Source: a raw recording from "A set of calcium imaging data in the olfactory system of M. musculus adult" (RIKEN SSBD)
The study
In vivo two-photon GCaMP imaging of the adult mouse olfactory system, from sensory neurons and their axon terminals in glomeruli to mitral/tufted cells. The collection was made to compare activity during nasal airflow (natural breathing, artificial sniffing or continuous flow) and during odors at several dilutions. This is one trial of many and was not chosen for what it shows.

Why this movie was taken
To record mitral/tufted cells (GCaMP3; dendrites in glomeruli, inferred) in a living, tracheotomized mouse given valeraldehyde 1:100 (inferred from the file label) for 12 s, under artificial sniffing, one cycle per 0.6 s (inferred). Stimulus times are not recorded; onset at about 55 s, hence an end near 67 s, is inferred from other trials. Both panels show the same 306 x 24 µm strip, 0.66 µm per pixel. Top: fluorescence, lightly smoothed. Bottom: dF/F against the mean of 48-53 s, 4 µm blur; black no change, red +30%, yellow +80%, white +150% or more, blue -25%, cyan -50%. The 288 frames, 0.097 s apart, each average 3 scans and cover 48.0-75.9 s of an 81 s recording. There is no motion or bleaching correction, so movement, focus drift or bleaching can also change the colours; detector offset was not subtracted.

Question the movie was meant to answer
Does fluorescence in this strip change around the odor exposure or with the sniff cycle, and if so where, when and in which direction?

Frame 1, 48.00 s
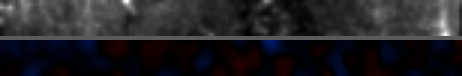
The strip most likely crosses the glomerular layer of a living mouse's olfactory bulb, where mitral and tufted cells spread their apical dendritic tufts. In each glomerulus, axons of sensory neurons sharing one odorant receptor release glutamate onto those tufts, while periglomerular and short-axon cells inhibit and reshape the input. Excited dendrites admit calcium through voltage-gated channels and NMDA receptors; GCaMP3 binds it and brightens, then dims over a few hundred milliseconds, so it blurs fast spiking. Because the mouse breathes through a tracheal tube, nasal airflow is set by the artificial sniff, separating odor delivery from breathing. Valeraldehyde will test which glomeruli here are driven, which are suppressed, and whether activity follows the 0.6 s cycle.

At present the output cells are in their pre-odor state. Diffuse neuropil fills most of the strip, probably intermingled dendrites, with a few brighter processes or cell parts, notably near the right end, and a darker, mottled zone right of centre that may be a border between glomeruli or a vessel. Departures from baseline are weak, patchy and of both signs, as expected from noise and small spontaneous fluctuations. This frame belongs to the reference period, so it cannot reveal absolute resting activity, and one frame cannot show sniff coupling.

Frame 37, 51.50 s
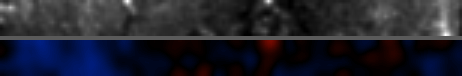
The dendrites at the left end of the strip already follow the sniff in clean air, before the inferred odor onset. Their GCaMP3 signal rises and falls about every 0.6 s, mostly reaching 5-9% above the reference mean and sinking 6-9% below it; the present moment is one of these troughs. The pulse extends over about 80 µm, up to the dark gap beside a bright process, and is nearly even across most of it. That is about the size of a mouse glomerulus (median effective diameter about 78 µm, PMC12686850), so these tufts probably share one input. Each airflow pulse probably makes their sensory neurons fire, mechanically or through traces of ambient odor; in other work airflow alone drove sensory axons in about half of the glomeruli (PMC13116878).

Averaged over whole cycles the signal drifts by only about 3%, so there is little slow gain or loss of calcium. Landmarks hold position to a small fraction of a micron, so movement is an unlikely source of the rhythm. The tissue farther along only flickers, with at most a 1-2% ripple near the other end.

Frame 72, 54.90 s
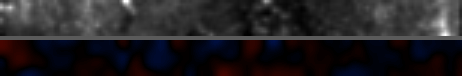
The left dendrites keep pulsing with the clean-air sniff right up to the inferred odor onset, without any lasting gain or loss of calcium. Their GCaMP3 signal peaks about every 0.6 s, at roughly +5 to +10%, with troughs near -7%, and its average over whole cycles stays within about 2% of the reference. Regular bursts of airflow-evoked sensory input would produce this; in other work output cells, especially tufted cells, also lock to the sniff without odor (PMC7378796). Bleaching or slow focus drift would not give a steady rhythm around a flat mean.

The rhythm belongs to this unit far more than to its neighbours. The dendrites beyond the dark gap show no clear pulse, and those near the other end only about 1%, so the glomeruli here differ in how strongly clean air drives them, probably because their receptor neurons differ in airflow sensitivity. No odor response is visible yet: the signal is close to reference everywhere at 54.90 s, and any odor effect must be judged against this existing rhythm.

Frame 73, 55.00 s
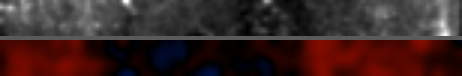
Mitral/tufted dendrites in two separate territories take up calcium together, probably as the first odor-laden sniff reaches the nose. Within one 0.097 s step, GCaMP3 rises about 11-12% across most of the left unit and across a stretch about 85 µm wide on the far side of the dark mottled zone, while the tissue between stays near baseline or slightly below. Both are glomerulus-sized, and the left one lies within the area that pulsed with clean-air sniffs, supporting the idea that its tufts share input. A synchronous volley of glutamate from sensory axons, amplified within each glomerulus, could produce so abrupt and even a rise.

The right territory is the clearer sign, because it hardly followed clean-air sniffs; the left rise alone would be only slightly larger than an ordinary inhalation peak, though it comes earlier than the next one was due. The unresponsive middle argues against a global brightness change, and fixed landmarks against sideways motion. Timing fits the inferred onset, but that is uncertain. Only persistence or repetition will show whether valeraldehyde drives these dendrites.

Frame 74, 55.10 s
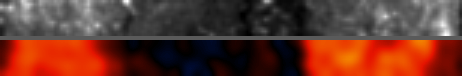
Mitral/tufted dendrites in both territories are still filling with calcium, and steeply: averaged over each, GCaMP3 climbs from just over +10% to +36% in the left and +39% in the right, locally about +45%, within a single 0.097 s step. The growth keeps to the same two outlines, about 65 and 90 µm wide, while most of the roughly 120 µm between them stays near baseline. A narrower band on the left unit's inner side, which had shared its clean-air rhythm, rises only about 15%. This is what one would expect if two glomeruli, each fed by its own receptor type, were strongly driven and the middle belonged to glomeruli not tuned to this odor. Within each, sensory glutamate, probably reinforced by excitation between sister tufts, would recruit the dendrites together; the sensor's own lag may hide a faster calcium rise.

The bright process at the right end changes less, by about 10-15%, so it may belong to another unit. The rise far exceeds the clean-air pulse and is sharply bounded, which makes a focus shift or ordinary flicker unlikely and favours valeraldehyde arriving with an inhalation. The middle shows no clear suppression.

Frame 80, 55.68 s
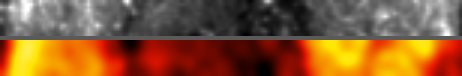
The two strongly driven dendritic territories now show what looks like sniff-paced calcium during the odor. In the right one, GCaMP3 climbs to about +65% by 55.29 s, sinks to roughly +40% by 55.58 s, then jumps back to +64% at 55.68 s, about 0.6 s after the first steep rise. A second inhalation probably delivers a fresh volley of sensory glutamate before calcium and sensor have recovered. One repeat does not prove an odor rhythm in this unit, but the interval matches the left unit's clean-air pulse and strengthens the case for valeraldehyde carried by the sniff. The left territory dips less, from about +62% to +55%, and dendrites in a band near its outer edge stay high and reach about +90%, perhaps through sustained firing or slower calcium clearance.

The middle dendrites are not simply untuned, as I suggested: they brighten from about 55.4 s, reaching roughly +20-27% beside the bright process at 55.58 s, then ease slightly. They rise while the right territory falls, so stray light from it is an unlikely cause. Weaker, later sensory input or delayed local-circuit excitation is plausible.

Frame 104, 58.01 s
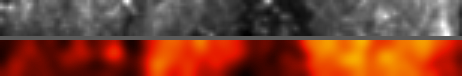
The middle dendrites now act as a third odor-driven unit, probably a glomerulus that fires later in each sniff. Across about 65 µm beside the bright process, their GCaMP3 signal averages +50% at 56.07 s, falls near +25% at 56.46 s, then recovers to +40% at 56.75 s. It keeps alternating with the right unit: at 57.62 s the middle is near +27% while the right is at +81%, and by 58.01 s the middle has risen to +35% as the right eases to +50%. The middle peaks about half a sniff, roughly 0.3 s, after the right. This opposition argues against stray light or a shared focus shift. Later-activated receptor neurons could set the lag, or early inhibition delaying these tufts; rapid inhibition from periglomerular and short-axon cells has been proposed for late-responding output cells (PMC6597857).

The left territory peaks with the right or slightly before it but fades: its successive peaks fall from +72% to +58%, +51% and +42%, while the right's stay above +80%. Receptor adaptation or growing periglomerular inhibition could explain this; it weakens my suggestion of sustained firing in the left's outer band, which also sinks, to about +17% by 58.01 s.

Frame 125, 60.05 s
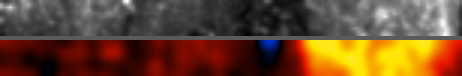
The three dendritic units keep responding to the odor but now follow different courses. The left one loses nearly all of its odor-driven elevation, while the right one stays strongly driven and the middle one answers later in the cycle. At 59.08 and 59.67 s, one sniff apart, GCaMP3 in the right unit is near +53% and in the middle near +26% both times, but the left slips from +4% to +2%. Three sniffs apart, at 58.30 and 60.05 s, the left falls from +27% to +8%, while the right goes only from +77% to +71%. The left still swings by 10-15% with each sniff, about as much as in clean air, so it is the raised average that disappears.

All three weaken somewhat, but the left does so far faster, so bleaching or falling odor delivery cannot be the whole cause; receptor-specific adaptation or inhibition within the left glomerulus is more likely. After longer odor exposures, glomerular habituation has been attributed to reduced sensory input (PMC4585128). The band at its inner edge fades less. The middle again dims when the right peaks, at 58.30, 59.37 and 60.05 s, supporting a stable phase difference but not revealing its cause. A small decrease in the dim mottled zone could be slight movement rather than suppression.

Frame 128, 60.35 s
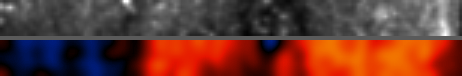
The middle dendrites take over from the right unit within a single sniff. In about 0.3 s their GCaMP3 signal climbs from +13% to +30%, while the right unit falls from +71% to +44%. These are consecutive samples, so the opposition is a real within-cycle lag rather than a product of comparing different sniffs. Later-firing sensory neurons, or release from early inhibition, could delay these tufts, whereas the right's decline probably reflects calcium clearance and sensor decay after its volley. A strand about 12-15 µm wide, between the dim zone and the right unit, rises with the middle, from +7% to +20%, so it may carry similarly delayed input.

The left dendrites go slightly below reference, from +8% to about -6% across most of their territory. That is no deeper than their troughs in clean air, near -7%, so it is probably an ordinary between-sniff low with the odor-driven elevation almost gone. Inhibition from periglomerular or short-axon cells may be starting to outweigh their sensory drive, but only a cycle whose peak also stays below the clean-air level would show suppression.

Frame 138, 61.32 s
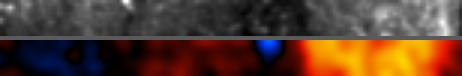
The sniff cycle still paces all three dendritic units, but the left one is now centred below its pre-odor average. Its GCaMP3 signal climbs with the right unit to about +2% at 60.64 s, falls to -11% at 61.03 s, and on the next inhalation lifts only to -1% at 61.22 s before easing to -3% now. In clean air the same peaks averaged about +6%. The pulse therefore survives with a swing near 10%, but around a mean of about -6%: periglomerular or short-axon inhibition may now outweigh the input, or adapted sensory neurons deliver less than they do in clean air. A slow local focus drift is not excluded.

The right unit swings from +68% to +39% and back to +65%. The middle unit still opposes it, peaking near +26% at 60.93 s as the right falls, slightly less than the +30% one cycle earlier, then dropping to +9%. It may be weakening too; one cycle cannot establish that. The deepening spot in the dim zone coincides with a neighbouring bright point, which suggests slight movement rather than inhibition.

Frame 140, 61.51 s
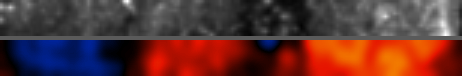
The delayed middle dendrites are taking their turn again in the sniff cycle, while the left unit enters another trough around its lowered mean. Over about 0.2 s, GCaMP3 in the middle climbs from +9% to +23%, mostly in the last step, as the right unit eases from +58% to +41%. This repeats the handover of two sniffs ago, so the lag is reproducible, probably from later sensory input or release from early inhibition. The thin strand beside the right unit rises with the middle again, from +4% to +14%, supporting shared timing. The middle is still climbing and remains below the +30% it reached at 60.35 s, so this sample neither confirms nor excludes gradual weakening.

The left territory falls from -3% to -10%, with the dip spreading more evenly across its tufts. Deepening as the right falls, and centred below reference for about two cycles, it probably combines net inhibition or lost sensory drive with a surviving sniff rhythm. The dip in the dim zone shrinks, consistent with slight movement.

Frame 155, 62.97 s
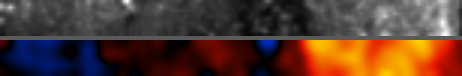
The middle dendrites now barely take a turn in the sniff cycle while their neighbours keep theirs. At 62.19 and 62.78 s, about one sniff apart, the right unit falls to nearly the same +33-34%, but the middle's GCaMP3 signal reaches +23% the first time and only +11-13% around the second. A rebound merely shifted later is unlikely, because by 62.97 s the middle is at +7%, and GCaMP3 would probably not clear a full response that quickly. The two preceding peaks, +26% and +23%, are also below those of the first sniffs of odor, so the unit is losing strength as well as varying. Adaptation of its receptor neurons, fluctuating sensory input or local inhibition could cut this turn short; one weak sniff cannot separate these or exclude a temporary lapse.

The right unit still rebounds to about +60%, arguing against lost odor or airflow. The left stays below reference, cycling between about -4% and -15% in step with the right and sinking slowly on average: sniff-timed input survives within net suppression.

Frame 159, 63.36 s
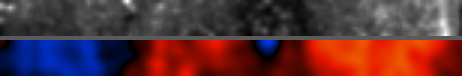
The delayed middle dendrites take their turn in the sniff cycle again, so the weak response was a lapse rather than a lasting loss. Their GCaMP3 signal stays near +5% through 63.17 s, then reaches +11% at 63.26 s and +20% at 63.36 s. One sniff earlier, with the right unit at a similar level, it was only about +11%. Fluctuating sensory input or local inhibition could make it nearly skip a cycle, on top of its slower decline from the +50% of the first odor sniffs.

The right unit peaks near +59% at 63.07 s and falls to +36%. The middle rises only once that fall is under way, which again argues against stray light and fits later sensory input or release from early inhibition.

The left dendrites sink from about -7% to -14%, and a band roughly 15-20 µm wide at their inner edge goes from +3% to -5%, up to the dark gap. The band moves in step with the left unit, as it did in clean air, which supports the gap as the glomerular border. It swings around zero, however, so net suppression or reduced sensory drive is not shared equally across the unit.

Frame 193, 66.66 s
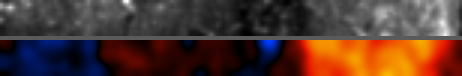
The three dendritic units settle into a steady sniff-by-sniff pattern, with the right still driven by the odor and the left held below its pre-odor level. Over more than five cycles GCaMP3 in the right unit keeps pulsing, its peaks easing only from about +60% to +50% and its troughs from about +36% to +28%, so valeraldehyde probably still reaches the nose, with mild further adaptation. Bleaching could add to so slow a decline.

The middle unit answers every sniff about 0.3 s after the right, but with uneven turns, peaking anywhere from +15% to +24%; its average is lower than earlier in the exposure. The present +5% is simply its low phase as the right peaks. Variable sensory input or local inhibition could set the size of each turn.

The left unit cycles between about -8% and -16% around a level mean near -12%, with roughly half the swing it had in clean air. Suppression has therefore stopped deepening, and it or sensory adaptation also reduces the response to each sniff. Its inner band pulses in step but around zero, now at +6%; it is probably a less suppressed part of the same unit, or mixed tissue.

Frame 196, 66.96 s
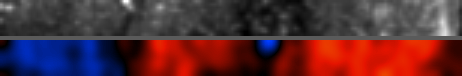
The middle dendrites take their delayed turn in the sniff cycle again. Their GCaMP3 signal stays near +3-5% through 66.76 s, then climbs to +11% and +20% in two steps, as high as at 63.36 s but below the +30% of 60.35 s: the unit has weakened during the exposure without falling silent. The right unit is already falling, from +50% to +30%, probably by calcium clearance and sensor decay after its volley. The strand beside the right unit again rises with the middle, supporting shared late input.

The left dendrites sink from -6% to -13% as the right falls, so suppression persists with its sniff rhythm. Their inner band turns from +6% to -5% out to the dark gap while the middle rises. The band thus follows the left unit's timing, as it did before the odor, and may be a less suppressed part of it, or mixed tissue.

Valeraldehyde should end about now, but the right's fall looks mostly like an ordinary trough; only a missing rebound would signal offset.

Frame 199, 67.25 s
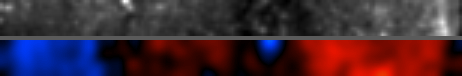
The expected volley of sensory input to the right unit fails to arrive, the first clear sign that odor drive is ending. At 67.25 s, about one sniff after its +50% level at 66.66 s, its GCaMP3 signal should be high again, but it has slid from +30% through +25% to +22%, below every trough since the response was established. This decline, with only a brief pause near 67.1 s, probably reflects calcium clearance and sensor decay with little or no fresh input, close to the inferred end of valeraldehyde. One skipped or weakened sniff would look the same, so the next cycle must also lack a rebound.

The middle dendrites fall from +20% to about +7% after what may be their last delayed turn.

The left unit deepens from -13% to -18% and is still at -16%, instead of lifting to -6% as one sniff earlier. Clean air alone used to lift this unit with every sniff, so the missing pulse means either that airflow faltered or that its sensory neurons or tufts no longer answer clean air as before. Suppression has not released, so slow inhibition or sensory adaptation may outlast the odor.

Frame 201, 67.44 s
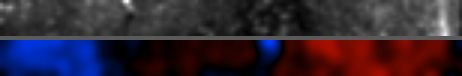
The right unit's dendrites keep clearing calcium right through the moment when their sniff-timed peak was due, so at least one full volley of sensory input is now missing. By the earlier timing the peak should have come near 67.27 s, yet GCaMP3 only slides from +22% to +14%, becoming patchier as it goes. The fall, roughly by half since 66.96 s, suits calcium extrusion and slow sensor decay without new glutamate release. This strengthens the case for odor offset, although one failed sniff is still possible until the next peak, due near 67.9 s.

The middle dendrites drop from +7% to +3%; their delayed turn is not due until about 67.55 s, so their silence is not yet evidence.

The left unit stays flat near -16% while both neighbours fade, without the lift that each sniff gave it in clean air. Its suppression therefore does not track their current calcium; lingering inhibition, adapted sensory neurons or weaker airflow could all hold it low.

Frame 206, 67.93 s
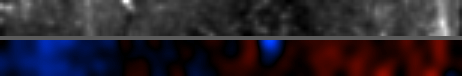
The odor response is now over in its sniff-timed form. The right unit's second consecutive peak, due near 67.9 s, is missing, and its GCaMP3 signal drifts from +14% to +7%, increasingly patchy. The middle dendrites also miss the delayed turn expected near 67.55 s and settle into small mixed fluctuations around zero. Two units with different timing falling silent together makes a single skipped sniff unlikely and fits valeraldehyde ending around 67 s, although failed airflow would look similar. The right unit's slowing decline probably reflects residual calcium extrusion and sensor decay.

The left unit starts to come out of suppression. It stays near -16% until about 67.7 s, without its usual sniff pulse, then eases to roughly -9% by 67.93 s, most strongly along a narrow process on its inner side, which visibly brightens. The right unit does not rise with it, so stray light is unlikely. Waning inhibition or recovering sensory input could release these tufts, but the lift also coincides with the expected inhalation peak, so it may be a clean-air volley; only persistence through the next trough would show lasting recovery.

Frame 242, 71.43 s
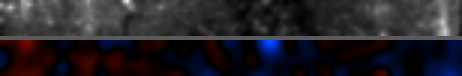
The tissue returns close to its pre-odor calcium state, and the left unit's suppression ends first. Its GCaMP3 signal rises from -9% to about zero within 0.3 s, by 68.2 s, then overshoots slightly, averaging about +4% from 68.5 s and peaking near +10% around 70.5-71.2 s. It stays there across whole sniff cycles, so lasting recovery rather than a single clean-air volley is shown, about 1.2 s after the inferred odor end. A weak pulse near the 0.6 s rhythm also returns, only about a third as large as before the odor. Lingering inhibition probably wanes, perhaps with a small rebound, or the sensory neurons recover part of their clean-air drive.

The right unit's leftover signal fades from +7% to about +2% by 69 s and to baseline flicker by about 69.5 s. Roughly half-second decay suits calcium clearance and sensor lag, though residual odor cannot be excluded. By 71.43 s its outer end is slightly negative, too weakly to separate after-inhibition from focus drift or bleaching. The middle stays quiet. The dim-zone spot persists without odor, again favouring slight displacement over inhibition; the tissue has shifted by a few tenths of a micron.

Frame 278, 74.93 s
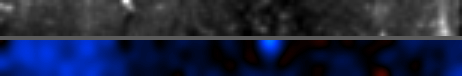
The left unit's dendrites lose calcium again without odor, so their recovery did not last. GCaMP3 falls from almost +10% above reference to about -16%, beginning soon after 71.3 s and crossing reference near 72 s, steepest between about 72.4 and 73.6 s, then slowing. The inner band falls last and less, and the dip then fills the territory up to the dark gap, the same extent that pulsed with clean-air sniffs, again favouring the gap as the border.

The fall continues through several whole sniffs, so phase is not the cause. Sensory drive in clean air has probably weakened, perhaps through changed airflow, or periglomerular inhibition has returned. The right and middle units are only faintly negative, so general bleaching cannot explain the drop, though a local focus change could contribute.

No comparable dip preceded the odor, when the unit pulsed around a flat mean. Three further trials on this strip show a similar late fall, starting between about 70 and 72 s, which makes a chance focus shift or a random spontaneous fluctuation unlikely. It may be a delayed after-effect of the exposure or a repeated change in airflow; without trials lacking odor these cannot be separated.

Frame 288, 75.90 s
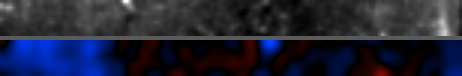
The left unit's dendrites stay in their low-calcium state, nearly 9 s after the inferred odor end. Their GCaMP3 signal holds between about -16% and -20% through more than one and a half sniffs, so the low level is not just a repeated trough. Any remaining ripple is no more than about 2%, far below the 7% swing to either side that clean-air sniffs produced before the odor. Sniff-timed drive to these tufts is therefore weaker now than in the original clean air, whether through reduced airflow, lasting change in their sensory neurons or sustained inhibition; a local focus change remains possible for the level itself.

The inner band eases from about -11% to -5% while the rest stays low, and the dark gap beyond it is near reference. A less suppressed inner part of the same unit fits this best, though mixed tissue is possible.

The middle and right units show only patchy flicker near baseline. Their silence, here and before the odor, supports the view that most of their earlier sniff-paced calcium depended on valeraldehyde.

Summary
Sensory axons excite mitral/tufted dendrites within glomeruli, while local interneurons limit and reshape that drive; GCaMP3 reports the resulting dendritic calcium with a lag. Before odor, the left unit, about 65 µm wide with a 15-20 µm inner band, already pulsed with the 0.6 s sniff, by about 7% to either side of a flat mean; the middle and right units hardly did. At 55.0 s the left and right units, probably separate glomeruli, filled with calcium together, averaging roughly +70-85% within 0.9 s. The units then diverged. The right pulsed with the sniff until about 67 s, its peaks easing from +88% to +50% and its troughs from about +54% to +28%. A middle unit joined from 55.4 s and peaked about 0.3 s after the right, with turns of uneven size that shrank from +50% to about +20%. The left weakened from 56 s and was centred below reference from about 60.4 s, levelling near -12% with about half its clean-air rhythm. From 67.25 s the expected peaks failed, and the right unit faded to baseline by about 69.5 s. The left recovered by 68.2 s, overshot slightly, then fell again to -16 to -20% between 72 s and the end.

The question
Yes for timing and place; the cause is less certain. The left and right units rise at 55.00-55.10 s, and the right and middle lose their sniff-timed signal at 67.25-67.93 s. Sniff coupling is present in the left unit before odor (48-55 s), and during odor in the right and left together and in the middle about half a cycle later. The left unit goes from strong increase to decrease. Three further trials on this strip repeat the whole sequence: clean-air rhythm, shared onset, left decrease from 60.6-62.7 s, recovery near 68.5 s and a second fall starting between about 70 and 72 s. The left decrease is therefore not a chance fluctuation, but the late fall without odor shows that changed airflow or slow after-effects must also be considered. Stimulus and sniff times are not recorded and no trial lacks odor, so valeraldehyde specificity is not established. Drift is a few tenths of a micron, and uncorrected offset makes amplitudes approximate.

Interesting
First, the middle unit rises while the right falls, suggesting that neighbouring glomeruli divide the sniff cycle. I am confident of the lag, but not whether later sensory input or early inhibition causes it; fast periglomerular and short-axon inhibition has been proposed for late output cells (PMC6597857). Imaging sensory terminals and tufts together, with recorded airflow and varied sniff rates, would help separate these.

Second, the left unit, the one driven by clean air, turns from excitation to a low-calcium state while the right stays driven, and its sniff pulse shrinks by about half. This could reflect receptor-specific adaptation or growing periglomerular inhibition. I am confident of the reversal, but not of its mechanism or of what causes the second fall. Blank trials with recorded airflow and focus tracking, then local GABA receptor blockade, would test it.

Third, the middle unit nearly misses its turn around 62.7 s and recovers by 63.36 s while the right keeps pulsing. Similar weak turns occur at other sniffs in the further trials, so they look like variability rather than a timed event. Near-threshold input or fluctuating inhibition could cause this. My confidence is moderate; many phase-aligned sniffs across odor dilutions would show whether weak turns become commoner as drive weakens.

